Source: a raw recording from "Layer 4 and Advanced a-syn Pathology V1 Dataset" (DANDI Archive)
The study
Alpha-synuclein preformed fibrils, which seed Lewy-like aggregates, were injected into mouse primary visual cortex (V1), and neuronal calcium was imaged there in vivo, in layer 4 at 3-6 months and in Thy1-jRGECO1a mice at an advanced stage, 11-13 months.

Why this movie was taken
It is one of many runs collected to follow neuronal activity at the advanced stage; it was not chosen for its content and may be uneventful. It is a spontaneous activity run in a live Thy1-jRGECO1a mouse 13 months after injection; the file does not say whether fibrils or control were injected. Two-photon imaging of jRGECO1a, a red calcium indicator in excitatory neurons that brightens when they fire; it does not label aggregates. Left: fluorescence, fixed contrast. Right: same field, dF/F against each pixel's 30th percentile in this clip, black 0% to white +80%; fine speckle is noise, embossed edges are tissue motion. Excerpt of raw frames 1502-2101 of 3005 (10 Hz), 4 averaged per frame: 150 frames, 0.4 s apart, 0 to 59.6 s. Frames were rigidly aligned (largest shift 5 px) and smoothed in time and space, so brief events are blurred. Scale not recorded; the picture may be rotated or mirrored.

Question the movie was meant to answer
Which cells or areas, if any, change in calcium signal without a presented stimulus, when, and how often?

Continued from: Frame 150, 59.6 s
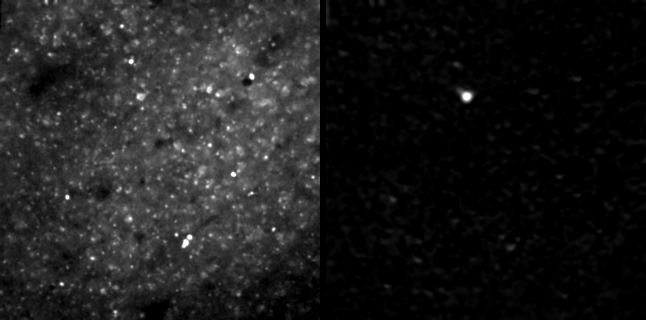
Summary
When a cortical excitatory neuron spikes, calcium enters through voltage-gated channels and jRGECO1a brightens; pumps and buffers then clear the calcium, and in Thy1-jRGECO1a mice the signal halves within about 0.1-0.2 s (PMC6181368). With no stimulus, firing depends on recurrent and thalamic input and arousal. Here the network was sparse. One soma-sized signal of about +20% at 0 s was gone by 0.8 s, probably the end of a short burst. A compact spot rose at 41.6 s, peaked at about +25% at 42.0 s and had mostly faded by 42.8 s, probably another brief burst. The brain jolted at about 7.6-8.0 s and shifted again several times, most clearly around 14-15, 42-44 and 46-49 s, without a clear population response. The whole field brightened by 2-5% around the two largest movements, from depth change, neuropil calcium or both.

One other neuron, at baseline at 26.0 s, passed +80% by 27.6 s and stayed above it to 59.6 s, with calcium also raised in a probable proximal dendrite. Its raw fluorescence, far less clipped than the dF/F, reached about +125% at 28 s, climbed to about +145% at 34 s and declined slowly to about +110% by the end, while the dendrite's signal roughly halved. The late climb points to renewed calcium entry; the decline to weakening entry or very slow clearance, with small shifts contributing.

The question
Partly answered. One neuron clearly changes: once, for at least 32 s, rising at 26.4-28.0 s and not recovered when the clip ends. A second probably finished a burst at 0 s; its start was missed. A third, at 41.6-42.4 s, is probably a brief burst in a cell or dendrite: it began before the main blur, brightened alone among several hundred bright puncta and faded while the displacement grew, but a focus change is not excluded. No area or population clearly fired together; the other local dF/F changes mostly followed displacement. Event rates cannot be estimated from one minute, and the averaging hides separate spikes within the long event. Weak responses and cells active throughout could be missed. Unknown treatment prevents any link to synuclein.

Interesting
1. One neuron holds high calcium for over 30 s while its neighbours stay quiet. In a one-minute clip from the same mouse a month earlier, the brightest transients stayed above half their peak for about 2 s at most. This could be prolonged firing on a plateau potential, as seen in rat layer 2/3 pyramidal cells in slices (PMC11630621), local hyperexcitability or failing calcium control. Its nucleus-like core stays dark, which argues mildly against a dying cell. I am sure of the elevation, not its cause. The run's remaining frames would show whether it recovers; targeted electrical recording would test for spikes, and later imaging would test survival. Phospho-synuclein staining of the same cell could look for an aggregate. In other mice, fibril seeding raised spontaneous activity without changing transient kinetics (PMC8643497), so a treatment comparison is needed.

2. Brain movements are not followed by a clear population response. This may be normal: in darkness, running engaged only about 28% of layer 2/3 excitatory V1 cells, against 47% during gratings (PMC5030095), and these movements may not be running. Confidence is low, because blur hides small responses and the faint field-wide brightening is unexplained. Tracking running and pupil in fibril and control mice, with correction for depth motion, would test this.

3. Many intense puncta show no firing-like transients. Indicator accumulates in lysosomes in these mouse lines (PMC6181368), and lipofuscin is another candidate. I am moderately sure they are not reporting firing here, but unsure what they are. Emission spectra, unlabelled littermates and lysosomal staining could distinguish these.

